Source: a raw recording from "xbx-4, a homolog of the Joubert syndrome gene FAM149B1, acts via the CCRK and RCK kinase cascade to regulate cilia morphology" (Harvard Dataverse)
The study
XBX-4 is the worm homolog of the Joubert syndrome protein FAM149B1. The authors filmed GFP-tagged XBX-4 in sensory cilia of live worms, in wild type and in mutants of dyf-18, which encodes the worm CCRK kinase. The deposit covers cilia of the AWA olfactory neuron and of amphid (head) and phasmid (tail) neurons.

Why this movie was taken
It is one of the wild-type AWA recordings, collected as possible material for kymographs and particle velocity measurements. All recordings were deposited, including ones the authors filed as not moving or discarded, so movement should not be assumed. The field is the head of a live worm. Grey is XBX-4::GFP, expressed from a gpa-4-derived AWA promoter (promoter and tag order inferred from the file name); dendrites and tissue autofluorescence may also appear. Single plane, one channel (488 nm), 269 frames about 0.301 s apart, 0 to 80.6 s; 512 x 512 px at 0.133 µm per pixel. No stimulus is recorded; age, immobilisation and body orientation are unknown. Frames are lightly smoothed at fixed contrast (gamma 0.7), without bleach correction; the brightest spots may clip. The stack was probably motion-aligned, so shifting black borders, which can hide part of the field, and whole-image jumps or rotations can be artefacts.

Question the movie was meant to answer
Where is XBX-4::GFP in wild-type AWA cilia, and does any of the signal change position over time; if so, in which direction and how fast?

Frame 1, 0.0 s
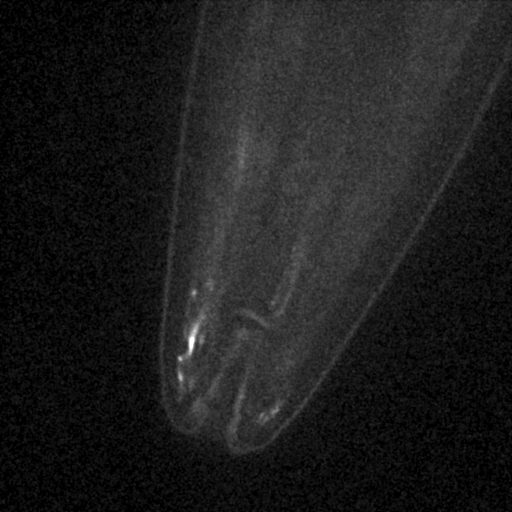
AWA is a paired olfactory neuron that senses volatile odours such as diacetyl. Each AWA sends a dendrite to the nose, where it ends in a cilium that, unlike the rod-shaped amphid channel cilia, opens from a single stalk into many fine branches enclosed by the amphid sheath glia (PMC3965213). Cilia make no protein of their own, so kinesin-2 motors carry cargo from the base to the tips and dynein returns it. In other C. elegans cilia this intraflagellar transport runs at roughly 0.5 to 1.3 µm/s; in AWA, the transport protein OSM-6 was seen moving in the stalk and only very rarely in the branches (PMC11593760). The recording asks whether XBX-4, homolog of a Joubert syndrome protein, travels this way, stays in place or diffuses; wild type is the reference for worms lacking the CCRK kinase DYF-18.

At this moment XBX-4::GFP is concentrated at the nose. One side holds an intense streak about 5 µm long, continuing tipward through a kink into a dimmer, beaded stretch. The streak is probably the stalk with the ciliary base at its rear, and the beads branches, because other wild-type AWA endings show a similar bright stalk opening into fine branches; no marker confirms the base. The fainter strand leading in from behind is probably dendrite. A weak beaded patch across the mouth lies about level with the beads, so it may be branches of the partner AWA cilium with its stalk out of focus. The cuticle and mouth lining are probably autofluorescent. A single frame cannot show movement.

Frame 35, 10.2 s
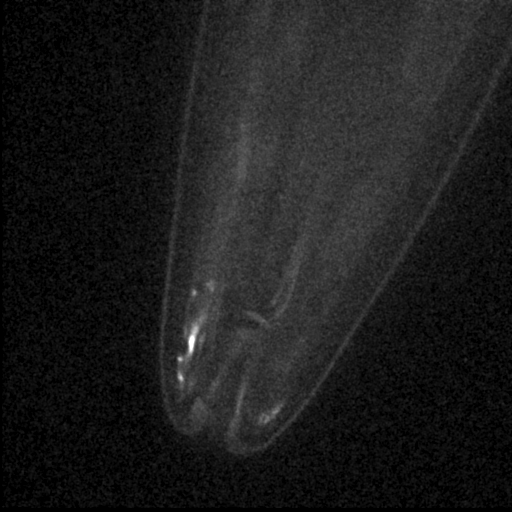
XBX-4 stays in place in the AWA ending over these ten seconds: the intense streak, the kink tipward of it and the beads beyond all keep their positions relative to one another and to the cuticle. Two faint spots behind the brightest point also stay put, the outer one about 6.5 µm back and the one nearer the midline about 8 µm back. A thin line joins the outer spot to the flank of the streak, so that spot may lie on a process of this ending, perhaps a branch turning back. The rear of the streak brightens by roughly a tenth between about 5 and 9 s without anything travelling along it, so a small focus shift is the likelier cause than protein arriving.

Much of the visible XBX-4 is therefore probably a standing pool, either bound to a ciliary or base structure or exchanging molecules without changing shape. Transport is not excluded. At 0.5 to 1.3 µm/s, a train would cross the 5 µm streak in about 4 to 10 s, and a few molecules riding it could be lost against so bright a background. The probable partner cilium also holds its place, its beads blurring with focus. No direction or speed can be assigned yet.

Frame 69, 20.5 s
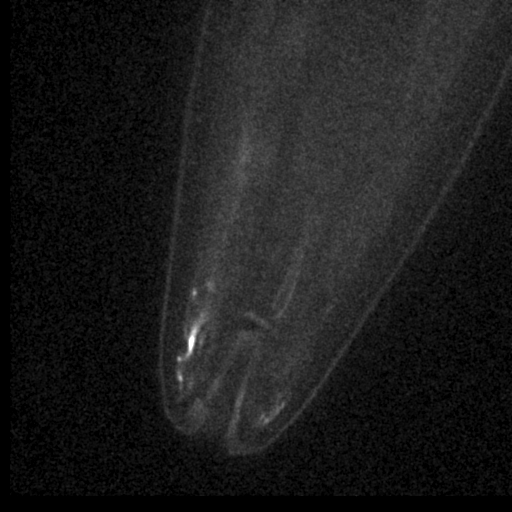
XBX-4 still holds a fixed layout in the AWA ending, so by 20 s the standing pool remains the best description of most of the signal. The intense streak keeps its place and rough length. The narrow bend joining it to the tipward beads now looks more continuous, and the beads look dimmer. Similar small changes come and go without shifting steadily along the cilium, so they fit slight tilt or focus drift better than cargo passing through.

The spot nearer the midline behind the streak has faded again while its neighbour persists, which supports the earlier focus explanation over protein arriving. The partner ending also looks thinner and dimmer without changing place. A faint fleck behind it, near the body wall, could be dendrite or noise and has no traceable path.

A stable pool could reflect anchoring at membrane or axoneme, or steady exchange; only bleaching and recovery would separate these. Intraflagellar transport beneath it remains possible, but no speed can be assigned.

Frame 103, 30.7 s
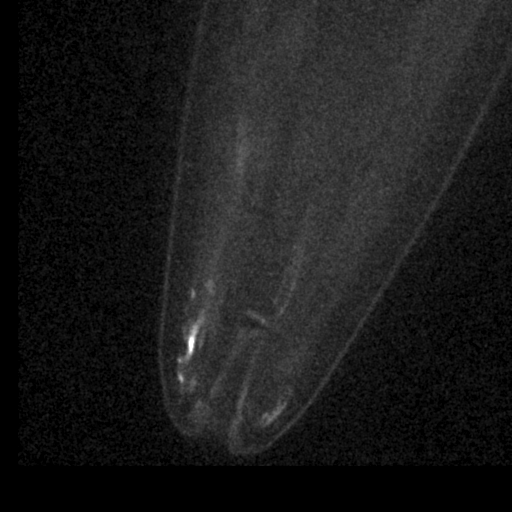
XBX-4 keeps its standing distribution in the AWA ending through 30 s, but the rear of the streak gives the first hint of a moving change. From about 27 s it brightens by 11-14%, and the brightest part of that gain slides about 1.3 µm toward the base by 30 s, or roughly 0.5 µm/s, before the gain drops away. Baseward cargo could do this. So could the focal plane sweeping along a tilted stalk: the line flanking the streak brightens slightly at the same time, and the gain is broad rather than a compact spot. One such pulse cannot decide between them.

The streak, the bend and the first beads otherwise hold their places, and the streak shows no clear net loss of brightness over the interval, although clipping could hide a modest decline. This fits a retained or steadily exchanging pool. A faint patch about 1.5 µm to the midline side of the distal bead has been there since the start at nearly constant brightness, so it is probably a neighbouring fine branch.

Of the two spots behind the streak, the midline one has strengthened while its neighbour has dimmed, without either travelling, and the partner ending has broadened in place. The body-wall fleck soon vanished, leaving no support for calling it dendrite.

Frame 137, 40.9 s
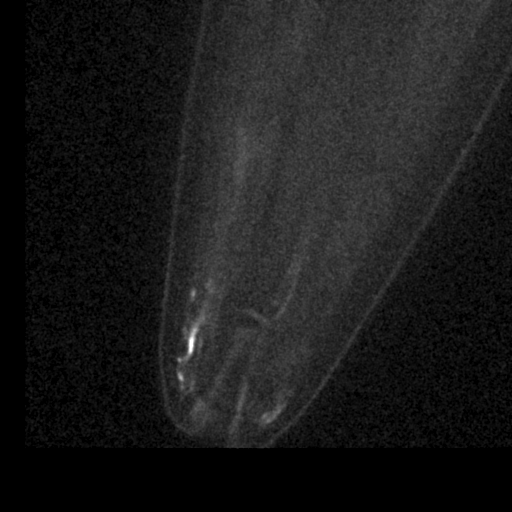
XBX-4 still occupies the same parts of the AWA ending at 40 s, which is long enough for a transport train to cross the 5 µm streak at least four times. The streak, bend and tipward beads keep their spacing, and no compact spot runs the length of the ending. Most of the visible protein is therefore probably retained, or exchanging too evenly to change the pattern; faint trains could still be hidden.

After a brief dimming at 32-34 s, the rear of the streak brightens again from about 38 s, by 12-16%, and the peak of the gain drifts about 0.9 µm toward the base by 40 s, again near 0.5 µm/s. This resembles the pulse at 28 s. Two pulses in the same place and direction keep slow baseward movement open, but the lines flanking the streak and the outer spot also brighten by about 3%, as a focal sweep along a tilted stalk would produce.

The partner ending has a brighter, rounder tipward end, but it is also in place. The mouth lining changes sharpness too, and the advancing lower border shows that the head crept forward about 2.4 µm in the raw field before alignment, so slight tilt or focus change is a real possibility. No direction or speed can be assigned with confidence.

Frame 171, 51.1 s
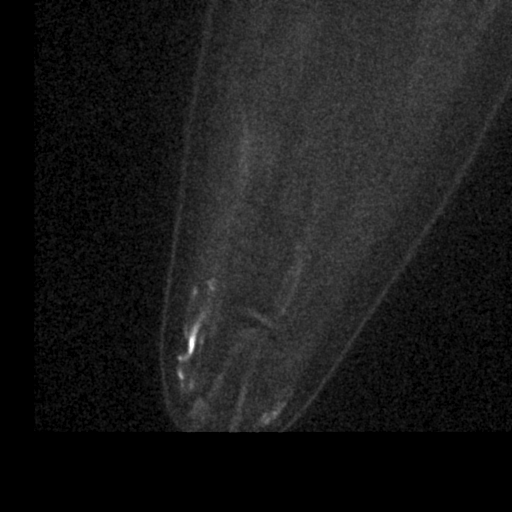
XBX-4 keeps its standing distribution in the AWA ending through 51 s. The streak, the bend and the first tipward bead hold their spacing, with no fluorescent feature making a sustained run toward tip or base. This continues to favour a pool that is retained or evenly exchanging, with any moving fraction too faint or too brief to stand out here.

The midline spot behind the streak is clearest from about 46 s, when it can be seen as the small irregular cluster it has been since the start, while its outer neighbour fades. Neither spot moves toward the streak, and no bead passes between them. The streak itself is now about a fifth dimmer than at the start, with the greatest fractional loss at its rear, whereas the bend has lost nothing. Surrounding tissue has dimmed by only about a tenth. Bleaching alone should not spare the bend, so the rear of the ending is probably also slipping out of focus as the head tilts; the strand entering the streak and the mouth lining soften over the same period. The partner ending also loses its rounded tip and looks thinner and more grainy in place.

The aligned view now cuts off the front of the nose, so protein in the most distal AWA branches could go unseen. No direction or speed can be assigned.

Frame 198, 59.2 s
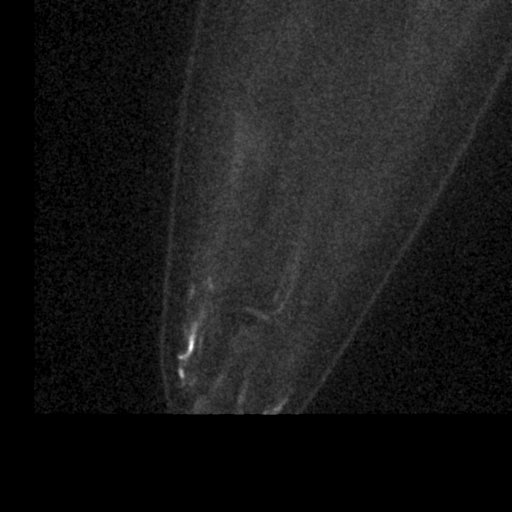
XBX-4 keeps its standing distribution in the AWA ending through 59 s, but its brightness shifts between parts of the ending. The streak has dimmed to about 70% of its starting signal, most strongly at the rear, and the faint patch beyond the first bead has weakened. Over the same seconds the bend at the streak's tipward end brightens by roughly a tenth and becomes a continuous hook. The gain is far smaller than the loss and rises in place, with no spot leaving the streak to supply it. A tilt that brings the bend into focus while the rear leaves it explains this better than export; some bleaching probably adds to the loss, since surrounding tissue is down about 13%.

The pharyngeal lining supports a tilt or focus change: its crosswise and lengthwise parts now meet in one clear elbow. The head has also turned by about two degrees around the streak, shifting both spots behind it by under 0.5 µm along with nearby tissue, with no sign of transport. A thin line beside the streak, on its midline side, has been present since the start and may be a neighbouring branch or process.

The partner ending looks narrower, but the advancing border now hides its tip, so it cannot show redistribution. Faint trains remain possible, and no direction or speed can be assigned.

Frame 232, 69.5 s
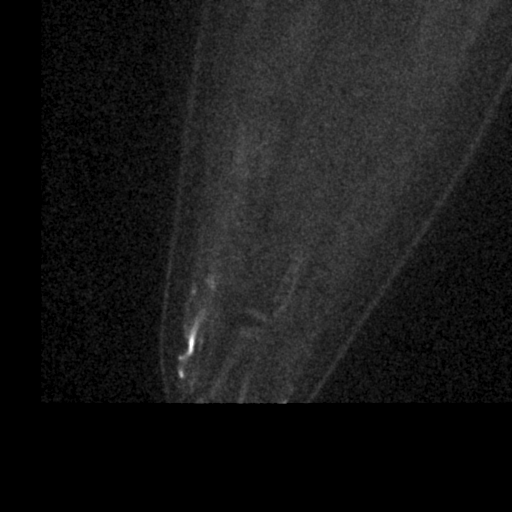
XBX-4 keeps its standing distribution in the AWA ending through 69 s: the streak, bend and first tipward bead hold their spacing, and no bead runs along them. The bend loses its extra brightness between about 61 and 66 s, and then the streak's rear portion sharpens, so a narrow bright line now reaches some 1-1.5 µm further back toward the dendrite. This rear part gains about 40% in place, with no spot leading it, while the pharyngeal elbow breaks into separate pieces and the thin midline line beside the streak fades. Bend down and rear up is the reverse of the change at 59 s, so the focal plane tilting back explains it better than protein spreading rearward.

The recovery is only partial. The streak as a whole gains a few percent and stays about 30% below its start, so bleaching remains a likely part of the loss.

The line along the streak's outer side, leading to the outer spot behind it, brightens too. It has been visible since the start, which supports that spot lying on a process of this ending. The midline spot broadens without travelling.

The border now hides nearly all of the partner ending, leaving it uninformative. No direction or speed can be assigned.

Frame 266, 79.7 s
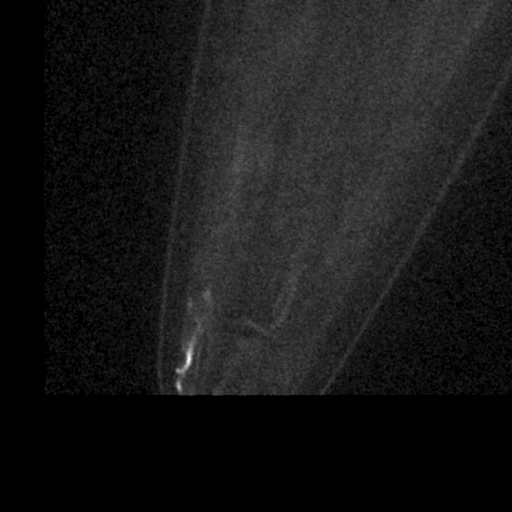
XBX-4 keeps its standing distribution to nearly the end of the recording. From about 73 s the streak, bend, both spots behind it and the pharyngeal elbow all shift forward together by 1.5 to 1.9 µm. That is the head moving, not transport: the head had already crept about 15 µm forward in the raw field, at roughly 0.2 µm/s, and the alignment, which had removed this creep, stops following it at about 72 s. An uncorrected kymograph would show the remainder as a false tipward slope of roughly 0.25 µm/s.

The narrow line behind the streak breaks up and fades without a spot travelling along it, while the bend brightens again and the first tipward bead looks longer and joined to it. The same pattern accompanied the dimmer streak at 59 s, and its recurrence supports repeated tilt or focus changes. The streak is now nearly 40% below its starting brightness and surrounding tissue about 17% below, so bleaching probably contributes as well.

Most visible XBX-4 is therefore probably retained or evenly exchanging in the ciliary region. The border hides everything beyond the first bead, and weak intraflagellar transport could still escape detection, so no direction or speed can be assigned.

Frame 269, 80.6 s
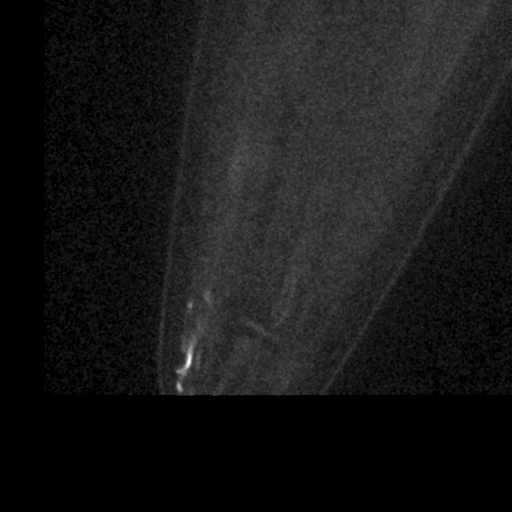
XBX-4 ends the recording in the standing pattern it began with. In this last second a transport train would cover only about 0.5-1.2 µm, and nothing along the streak, bend or first tipward bead moves that far. The outer spot behind the streak becomes more compact and brighter in the final frame, without shifting and with nothing seen arriving, so focus or noise explains it better than delivered protein. The pharyngeal elbow parts again while the narrow line behind the streak fades further, so the pharynx probably tilts or moves partly independently of the cilium.

Over 80 s, most visible XBX-4 in this wild-type AWA ending is probably retained or evenly exchanging in and near the ciliary stalk. A compact train adding about a tenth to the streak's typical brightness should have stood out, and none did. The only candidates for movement are the two broad pulses near 28 and 38 s, whose peaks drifted about 1 µm toward the base at roughly 0.5 µm/s; focus change could have made both. Fainter transport cannot be excluded. Bleaching and recovery would separate anchoring from exchange, and a base marker would place the pool.

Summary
AWA senses odours through a branched cilium at the nose. Cilia depend on imported protein; in AWA, other work saw intraflagellar transport in the stalk but only very rarely in the branches (PMC11593760). Here XBX-4::GFP was concentrated from 0 s in a streak about 5 µm long, probably the ciliary stalk and base, with a bend and dimmer beads tipward and two faint spots behind. That arrangement persisted to 80.6 s, long enough for several crossings at known transport speeds, so most visible XBX-4 is probably retained or evenly exchanging.

The streak lost nearly 40% of its brightness, most strongly at the rear, while the bend lost none and surrounding tissue lost about 17%. Bleaching alone does not fit this; tilt or focus change probably adds to it, as when the bend brightened and the rear dimmed at 59 s and the reverse happened by 69 s. The head crept about 15 µm forward in the raw field. Alignment removed this until about 72 s, after which the streak, bend, spots and pharyngeal lining shifted forward together by 1.5-1.9 µm. The alignment border hid the front of the nose by 51 s, and later the partner ending and distal beads.

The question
The movie answers this partly. XBX-4::GFP is concentrated in the AWA ending, probably the stalk and its base region, with weaker signal tipward and in spots behind; no marker fixes the base. The frames at 0, 20.5, 51.1 and 69.5 s show this arrangement in place, though dimming. The shift after 73 s is shared with surrounding tissue, so its apparent slope of about 0.25 µm/s is not transport. With head drift removed and every frame used, no sustained directed movement appears, and a compact train adding about a tenth to the streak's typical brightness should have been visible. Two brief, broad brightenings of the streak's rear, at 27-30 and 38-40 s, drifted about 1 µm toward the base at roughly 0.5 µm/s. They are candidates for baseward movement, but a focal sweep along a tilted stalk could produce them, so I assign no transport speed. Fainter trains, exchange within the bright pool, and movement in hidden distal branches remain possible.

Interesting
1. XBX-4 is uneven along the ending, with a bright streak and dim distal beads. Other wild-type AWA endings in this set also show a bright stalk and dim branches. A proximal compartment might retain XBX-4, though thickness, focus and overlapping membrane could contribute. I am fairly sure of the pattern, not the cause. Test: z-stacks with transition-zone, axoneme and membrane markers, plus photobleaching of the streak.

2. Two spots persist about 6.5 and 8 µm behind the brightest point (0-80.6 s). A thin line joins the outer one to the flank of the streak from the start, so it may sit on a branch turning back from the stalk. The midline one, a small cluster, could be a dendritic store of XBX-4 or part of another process. Their persistence is fairly certain; their identity is not. Test: an independent AWA membrane marker, with vesicle and basal body markers.

3. The bend tipward of the streak keeps its form while the head creeps some 15 µm. It is probably where the stalk divides into branches, seen in projection; surrounding sheath glia may hold it in shape. I am moderately sure of the first and guessing at the second. Test: two-colour glia and cilium imaging, electron tomography, or glial ablation.

